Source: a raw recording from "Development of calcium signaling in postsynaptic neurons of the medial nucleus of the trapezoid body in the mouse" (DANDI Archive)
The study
The medial nucleus of the trapezoid body (MNTB) is an auditory brainstem relay of glycinergic neurons, each driven by a giant glutamatergic synapse, the calyx of Held. The authors image calcium in slices from mice aged one day to three weeks, spanning hearing onset (about day 12), while giving receptor agonists or trains of electrical stimuli, to ask how calcium signalling through these receptors changes with age.

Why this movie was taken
It is one recording of many, not chosen for what it shows, and may be uneventful. NMDA, agonist of NMDA-type glutamate receptors, was applied to an MNTB slice from a female mouse, postnatal day 7; times and doses are not stored. Widefield GCaMP fluorescence brightens as calcium rises. Left: fluorescence, uncorrected for bleaching. Right: dF/F against the first 40 s, roughly bleaching-corrected (dark grey none, black -11.9%, white +35.7%), background not subtracted. No motion correction: paired light and dark edges suggest movement, slowly darkening cells may be bleaching, bands or uniform shifts may be optical. 0 to 594.8 s, 100 frames about 6 s apart (every second raw frame), pixels binned 4x4; scale unrecorded; orientation may be rotated or mirrored.

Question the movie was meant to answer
Does calcium in MNTB cells change when NMDA is applied at this age, and if so when, in which cells and for how long?

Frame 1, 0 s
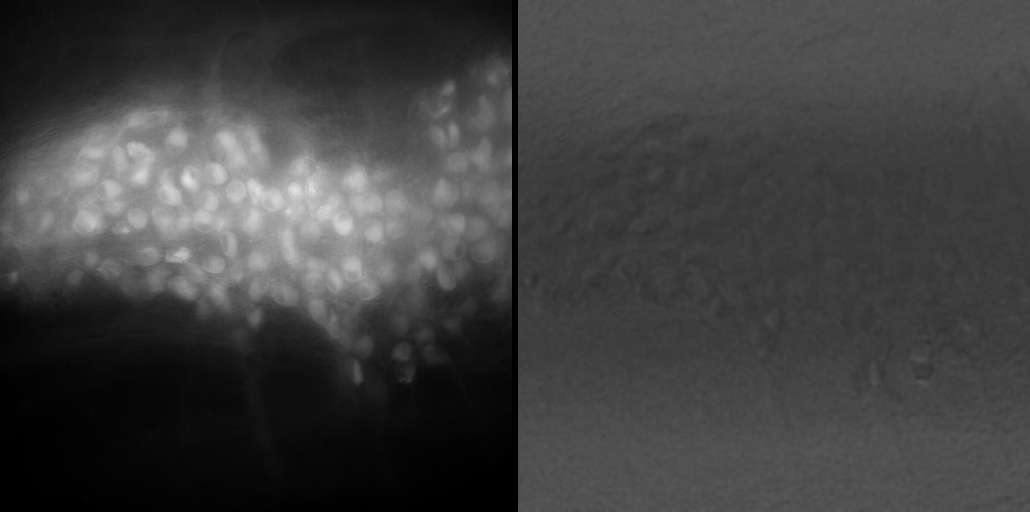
The MNTB principal neurons sit at rest, packed as rounded cell bodies in a dense band, with GCaMP reporting their cytosolic calcium. In other work, each neuron at this age, before hearing onset, is typically contacted by one large calyx of Held, whose glutamate opens fast AMPA receptors and slower NMDA receptors. NMDA receptors pass calcium directly, but need a co-agonist (glycine or D-serine) and are blocked by magnesium near resting potential. Bath NMDA therefore tests how many functional receptors the cells carry. Any rise would combine entry through those receptors with entry through voltage-gated channels opened by the depolarization, set against pumps, exchangers and mitochondria that remove calcium. Before hearing onset, MNTB neurons are reported to use GluN2A/2B-containing receptors (PMC5541344). Whether NMDA currents shrink after hearing onset or persist with faster kinetics is disputed, but P7 neurons should carry receptors to respond with.

No response is under way: the dF/F is nearly flat across the nucleus, and the paired edges at a few lower-margin cells suggest slight movement. The brightness differences between somata probably reflect indicator expression and depth as much as resting calcium, although the few brightest could be calcium-loaded, damaged cells. The haze between somata probably mixes processes with out-of-focus neurons, so weak responses may be diluted.

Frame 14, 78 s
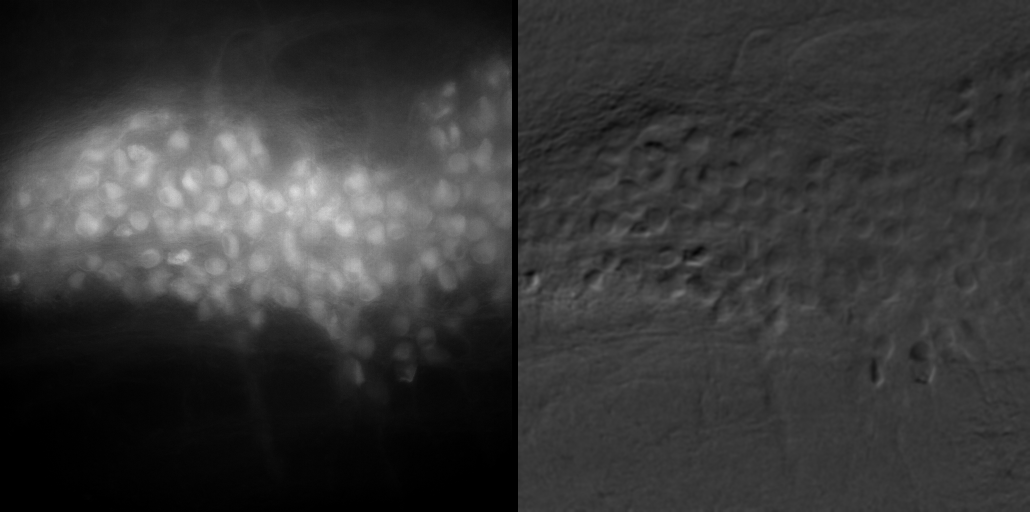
The MNTB neurons still hold their calcium near baseline, with no clear sign that NMDA has engaged their receptors. What changes is tissue position: the slice starts to creep at about 36 s, makes most of its move by about 60 s and then creeps on more slowly, giving somata paired light and dark rims rather than the filled brightening expected from a cytosolic calcium rise. The non-neuronal margins and a vessel-like strand outside the nucleus show the same edges, so the shift is not specific to neurons. It is about twice as large at one end of the nucleus as in its middle, suggesting the slice flexes or tilts as well as drifts.

A change in bath flow could push the slice this way, perhaps as solutions are switched, but that is a guess. NMDA-driven swelling is less likely, since calcium entry should accompany or precede it. The brief brightening at 60–66 s is confined to the dim tissue on both sides and spares the nucleus, so it is optical. Small responses could be hidden by the movement, but a large, synchronous one is absent.

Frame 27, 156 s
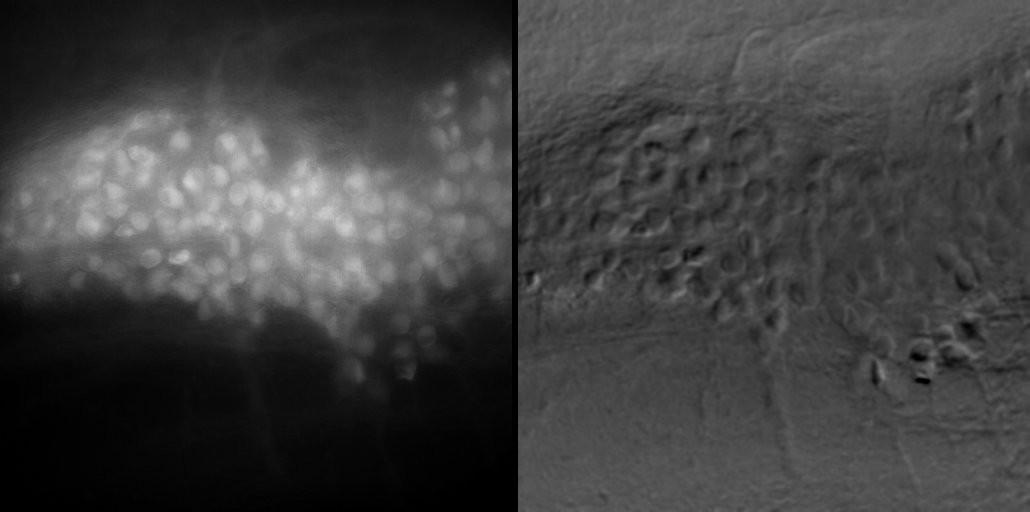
The MNTB neurons still show no convincing calcium response: their somata stay near baseline, and none fills with the sustained brightening expected if NMDA receptors were admitting calcium and depolarizing the cells. Either NMDA has not yet reached them at an effective level, or its effect is too small to separate from movement. Magnesium block or scarce co-agonist could also keep receptors that are present from conducting, but the frames cannot distinguish these.

The tissue has not stayed settled. From about 100 s a small group of neurons at the lower margin, toward the opposite end of the nucleus, develops strong paired light and dark edges, and the fibre-like strands beside them shift too. This local movement runs against that of the first displaced end and is still growing at 156 s, so the slice is deforming, and the dark patches in these cells are not good evidence of falling calcium. Some cells there also change sharpness, as if they were moving in depth.

The cell-poor tissue above and below the nucleus brightens and dims together, which is optical. At 156 s, however, only the tissue above the upper border gains brightness, so something there may be starting to respond.

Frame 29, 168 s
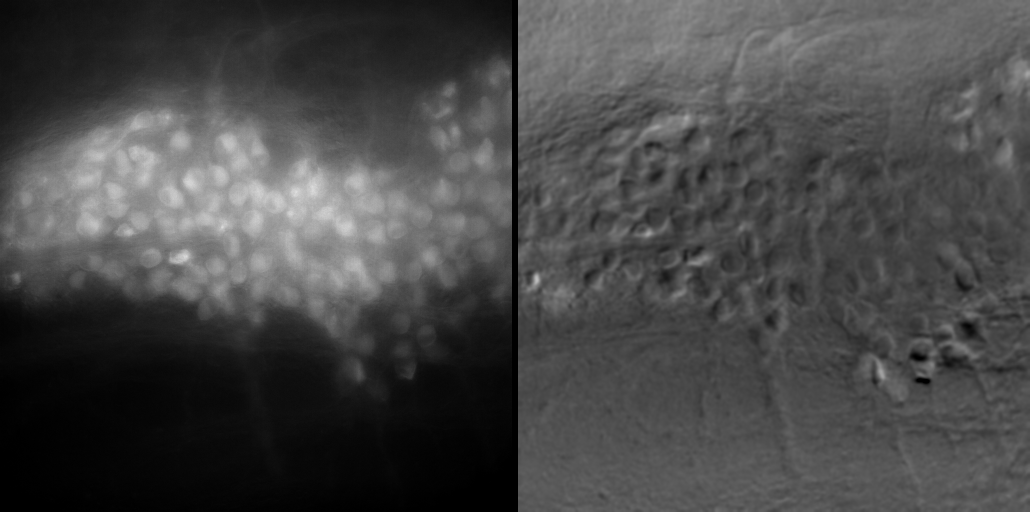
The first convincing calcium rise is beginning, in scattered groups at the edges of the nucleus. At 162 s the change is slight; by 168 s, neurons in the outlying cluster at one end brighten across their somata, as do a pair on the lower margin and patches along the upper and lower edges at the opposite end. The older paired edges elsewhere barely change, so fresh movement is a poor explanation. The dim tissue above the upper border also gains about 4–5% between 156 and 168 s, far more than the tissue below. That difference is not the usual shared flicker, so dim dendrites or out-of-focus neurons there may be responding too.

This gradual, multi-site onset fits NMDA reaching an effective level, with calcium entering through NMDA receptors and probably through voltage-gated channels as the cells depolarize. The packed middle still shows little. Marginal cells may get the agonist sooner or be more sensitive, but with background not subtracted, the dense haze could also hide an equal rise in the middle.

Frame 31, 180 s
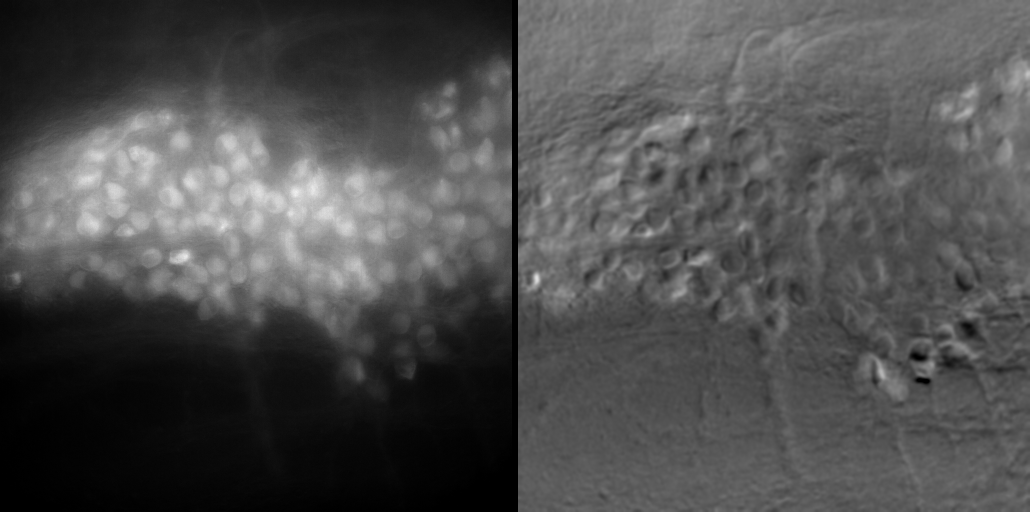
The calcium rise is spreading inward from the edges, as more MNTB neurons join and the early responders climb further. At 174 s the additions are modest. By 180 s the outlying cluster and the lower-margin pair are brighter, individual somata inside the packed nucleus are filling, and the opposite end lightens broadly, including the haze between cells. The surrounding tissue barely changes and the old paired edges stay put, so neither an optical shift nor new movement explains this well.

The staggered, graded recruitment suggests NMDA is still building up in the tissue, with each neuron responding according to local dose, receptor number and how far depolarization has relieved its magnesium block. That relief admits more current and could steepen the rise. The brighter haze may come from dendrites or out-of-focus somata. Recruitment in the interior weakens the idea that only marginal cells are sensitive; a delay or masking by haze now fits better. Much of the centre remains weak, and no recovery is visible.

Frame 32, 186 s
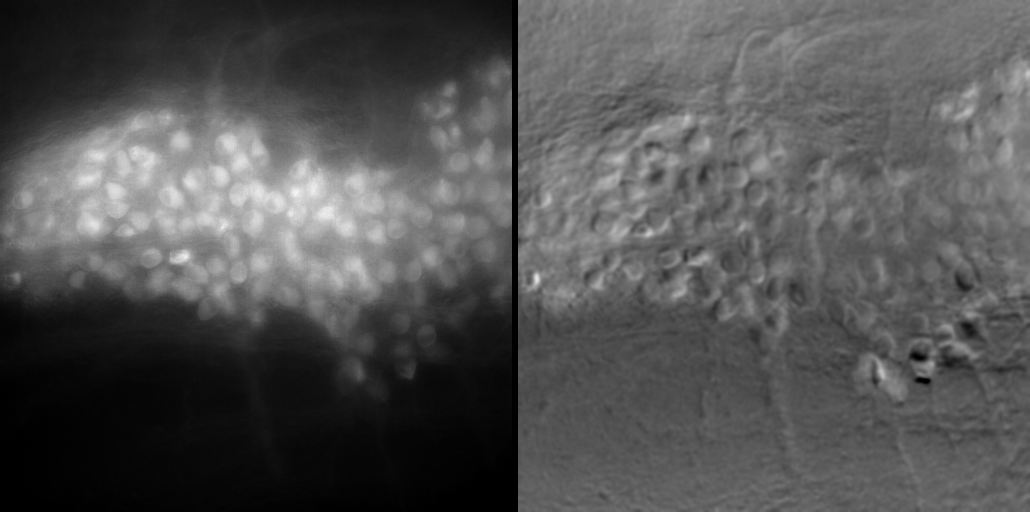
The MNTB calcium rise is now reaching individual neurons in the packed middle, which lag the neurons at both ends and along the upper edge. The broad order is edge to middle, with scatter between neighbours. Over these 6 s several interior somata fill across their whole area: a few neighbours in the upper middle lighten together, and one toward the lower edge, barely distinct before, now stands out as a filled oval. Somata next to them stay dark, and the old rims keep their positions, so this is calcium rather than new movement. The earliest responders, in the outlying cluster and on the lower margin, change much less.

The overall gradient fits agonist reaching the edges first. Close neighbours should see similar NMDA, so their different timing probably reflects depth, receptor number or resting potential, which sets magnesium block. A regenerative step, such as firing that opens voltage-gated calcium channels, could also make recruitment abrupt, but 6 s sampling cannot show spikes. Dark cells may still be masked by displacement or haze. No neuron is clearly recovering.

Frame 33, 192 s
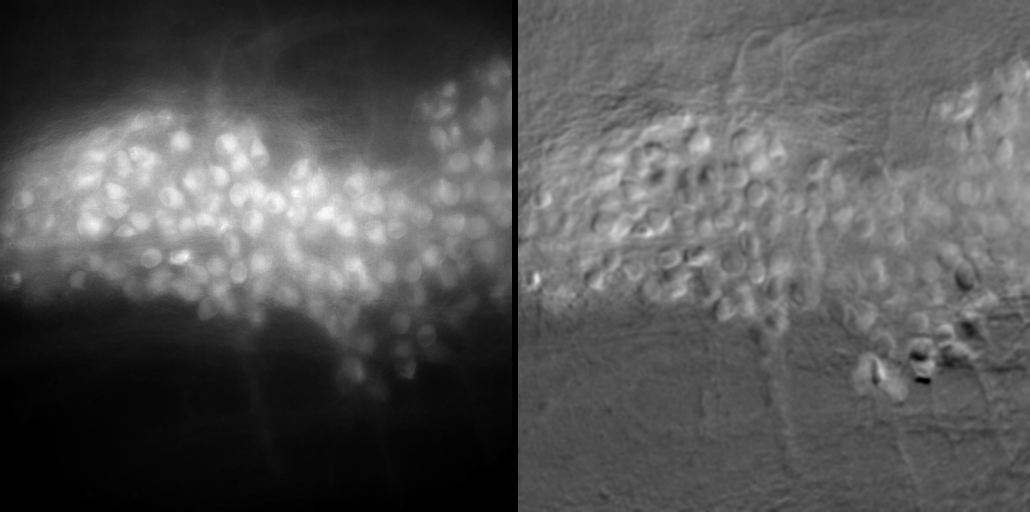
The calcium rise is now becoming general across the packed middle of the MNTB, with many neurons climbing together as well as new ones joining. The upper-middle neighbours that filled at 186 s are brighter still. Several weak somata in the centre and along its lower edge now lighten across their bodies, and a soma that looked dark inside its displaced rim has moved back toward baseline. That supports the suspicion that displacement was masking responses in some "dark" cells.

The haze between somata rises too, probably from dendrites and out-of-focus neurons. The dim tissue above and below the nucleus darkens slightly meanwhile, and the old rims hold their places, so neither a field-wide optical change nor fresh movement explains the rise.

NMDA is probably still building up in the tissue, with calcium entry outpacing clearance in most visible cells. The earliest neurons of the outlying cluster barely change, which could be an approaching plateau, whereas the lower-margin pair is still climbing even though the tissue around it dims. No recovery has begun.

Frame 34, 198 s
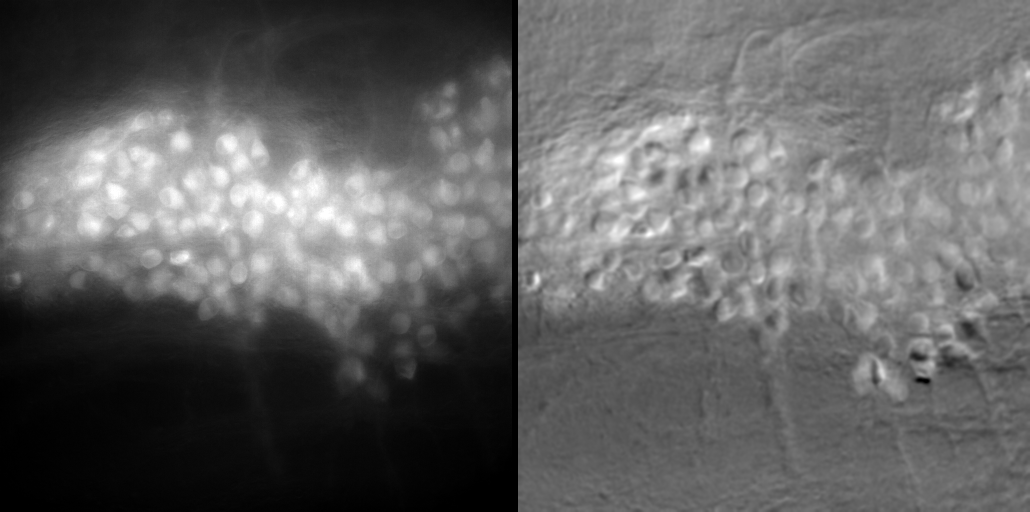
The MNTB neurons are still gaining calcium, most strongly toward the end of the nucleus opposite the outlying cluster and in a second patch in the lower part of the centre. Somata along the upper edge and in the adjoining upper middle brighten further, and the haze between them rises too, probably from dendrites and out-of-focus neurons responding together. Cell-poor tissue above and below also lightens by about 4%, so part of this step is optical, especially in dim parts of the slice. The gain within the bright nucleus is more likely calcium, because earlier steps of this flicker left the nucleus almost unchanged.

Entry through NMDA receptors and any voltage-gated channels they recruit therefore still seems to exceed clearance here. The first neurons of the outlying cluster gain no more than the flicker, which fits a plateau where entry is nearly balanced by pumps, exchangers and mitochondrial uptake. One of the lower-margin pair, by contrast, is still climbing well above its surroundings. A few upper-middle somata keep dark patches between bright neighbours, but these match the old displaced rims and do not show falling calcium. No neuron is clearly recovering.

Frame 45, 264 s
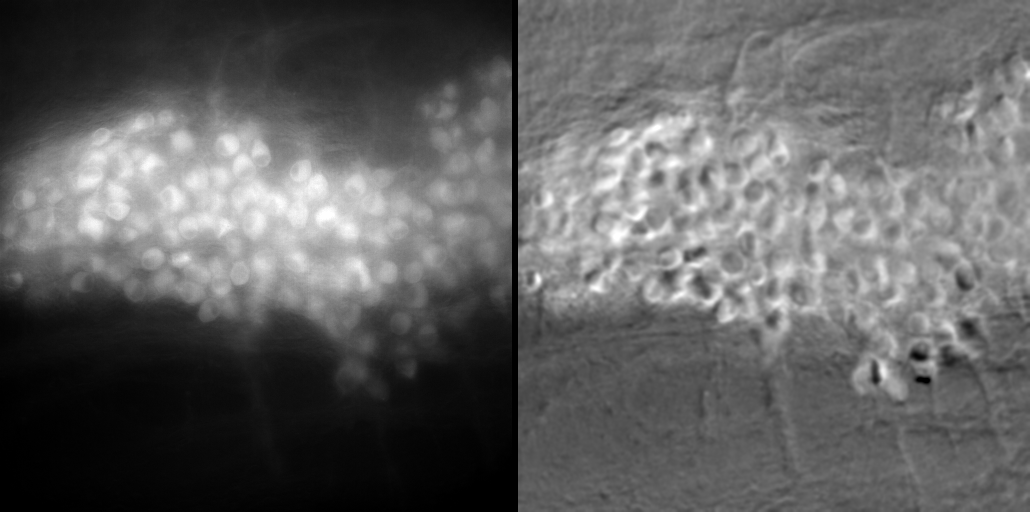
The MNTB calcium rise reaches its top by about 204 s and then holds as a plateau. Averaged over the nucleus, the signal stays about 17–18% above baseline through 264 s, so the population as a whole is not recovering and entry through NMDA receptors and any recruited calcium channels is roughly balanced by clearance. The first responders in the outlying cluster do slip back slightly, and the upper-middle somata lose a little from their peak.

Many somata nevertheless develop darker centres from about 228 s while the gaps between them brighten. Light moving from cell bodies into gaps, with no loss overall, points to a change of focus rather than falling somatic calcium. Some somata blur, and others along the upper and lower borders become sharp, with rims and nuclei newly visible, so the slice has shifted in depth as well as sideways.

Swelling could drive such a shift: in cortical slices, ischaemic swelling lifts cells out of the focal plane (PMC6305551). Whether NMDA does so here is a guess. Local calcium loss in a few somata remains possible, but a general reversal is not shown.

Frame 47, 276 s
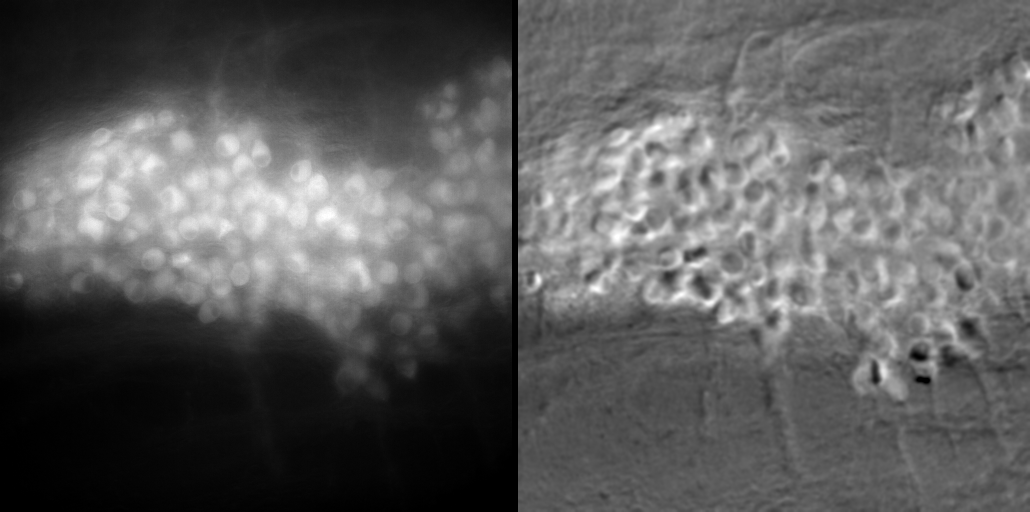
The MNTB neurons step down slightly from their calcium plateau. Over these 12 s the nucleus as a whole loses about 2 of its 18 percentage points, in somata and gaps alike. The cell-poor tissue above and below dims by about 1 point too, so part of this step is optical, but the larger fall inside the nucleus could be the first small excess of clearance over calcium entry. The nucleus still holds most of its rise, so NMDA receptors are probably still engaged.

The pattern of dark centres and bright surrounds remains, and the slice keeps drifting slowly. This pattern fits somata leaving the focal plane while others enter it, and does not separate cells that clear calcium from cells that do not. The lower-margin pair is still bright. No neuron shows a second rise.

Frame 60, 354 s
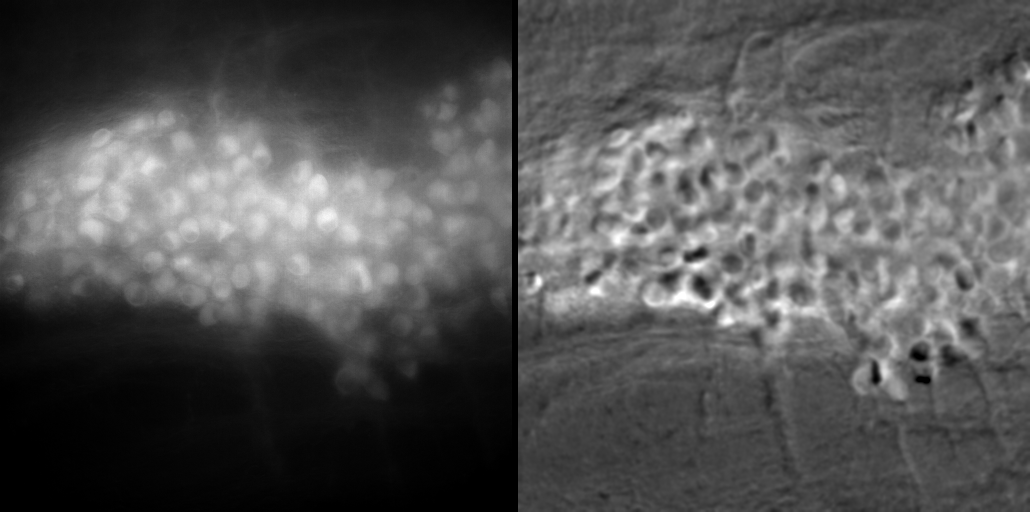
The MNTB neurons let their calcium signal down slowly over this interval, with no second rise. Averaged over the nucleus it falls from about 16% to 13–14% above baseline, roughly 2 points per minute, so clearance exceeds the remaining entry by only a little. NMDA may be washing out slowly, or the receptors may be desensitizing, and bleaching beyond the rough correction could contribute. Most of the rise is still present. The cell-poor surroundings flicker, dipping at 300, 336 and 354 s, but the nucleus follows a steadier course.

Somata in the upper middle and along the lower edge darken more than this, some below their starting level, while the gaps between them stay raised. The slice is still drifting toward the lower edge and in depth: some somata blur, while others become sharp. This explains fixed positions falling below baseline beside bright ones better than local calcium clearance does. The bright strip just beyond the lower edge, at the end opposite the outlying cluster, fits the nucleus sliding over that tissue. The lower-margin pair also sharpens as it comes into focus, so its brightness is weak evidence of sustained calcium.

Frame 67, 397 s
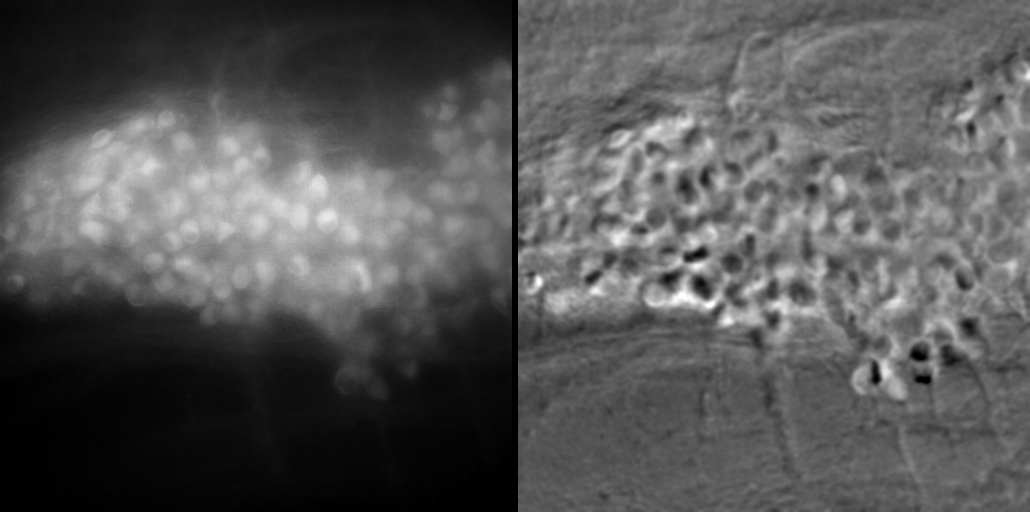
The MNTB neurons keep losing calcium signal slowly between 354 and 397 s, with no second rise. The nuclear average goes from about 13.5% to 11.6% above baseline even though the cell-poor tissue on both sides brightens by about 4 points over the same interval. The two moving in opposite directions means the fall in the nucleus is not a field-wide dimming. Clearance therefore still runs slightly ahead of entry, and about two thirds of the plateau remains, unless bleaching beyond the rough correction accounts for some of the loss.

The mosaic of dark somata, raised gaps and a bright strip beyond the lower edge persists because the slice continues its slow drift. Outlines do not simply soften: some somata blur while others, including the lower-margin pair, now show crisp rims and dark nuclei. That is a change in the depth being imaged. It leaves a role for tissue swelling open, but it means single somata at fixed positions cannot report how calcium is recovering, whereas the average over many cells can.

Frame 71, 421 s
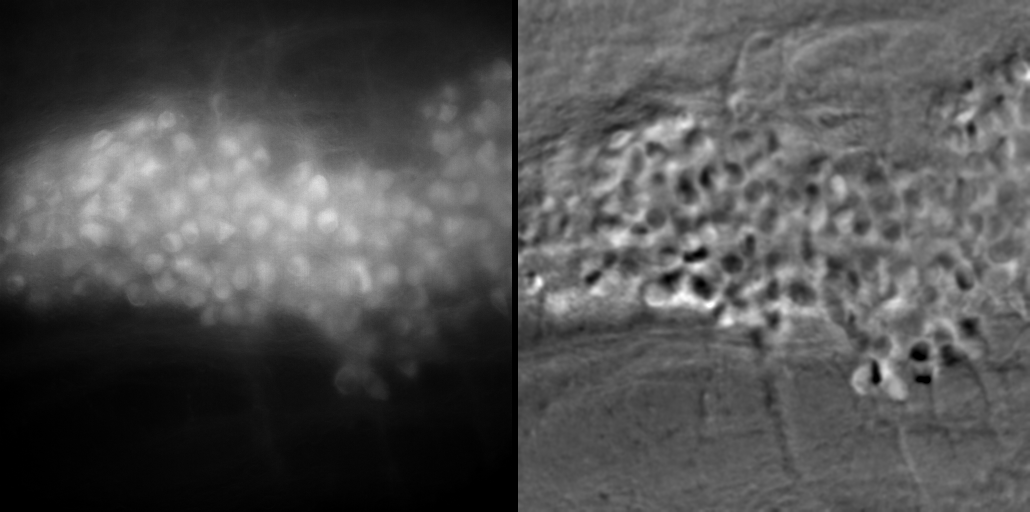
The MNTB neurons now begin to recover faster. The nuclear average falls from 11.6% to about 9% above baseline in these 24 s, roughly 6 points per minute against about 2 before, and somata and gaps dim together. The cell-poor tissue on either side barely changes, and the slice drifts at its earlier pace, so neither flicker nor a new movement accounts for the change in rate.

A steeper, shared decline is what falling agonist would give: fewer open NMDA receptors, repolarization that restores magnesium block and closes voltage-gated channels, and clearance by pumps and exchangers getting ahead. Washout is therefore a likely cause, although its timing is not recorded. No cell flashes or rises on its own, though brief transients could fall between samples. The lower-margin pair is still bright, but it has come into sharper focus, so its brightness is weak evidence that these two neurons are holding high calcium.

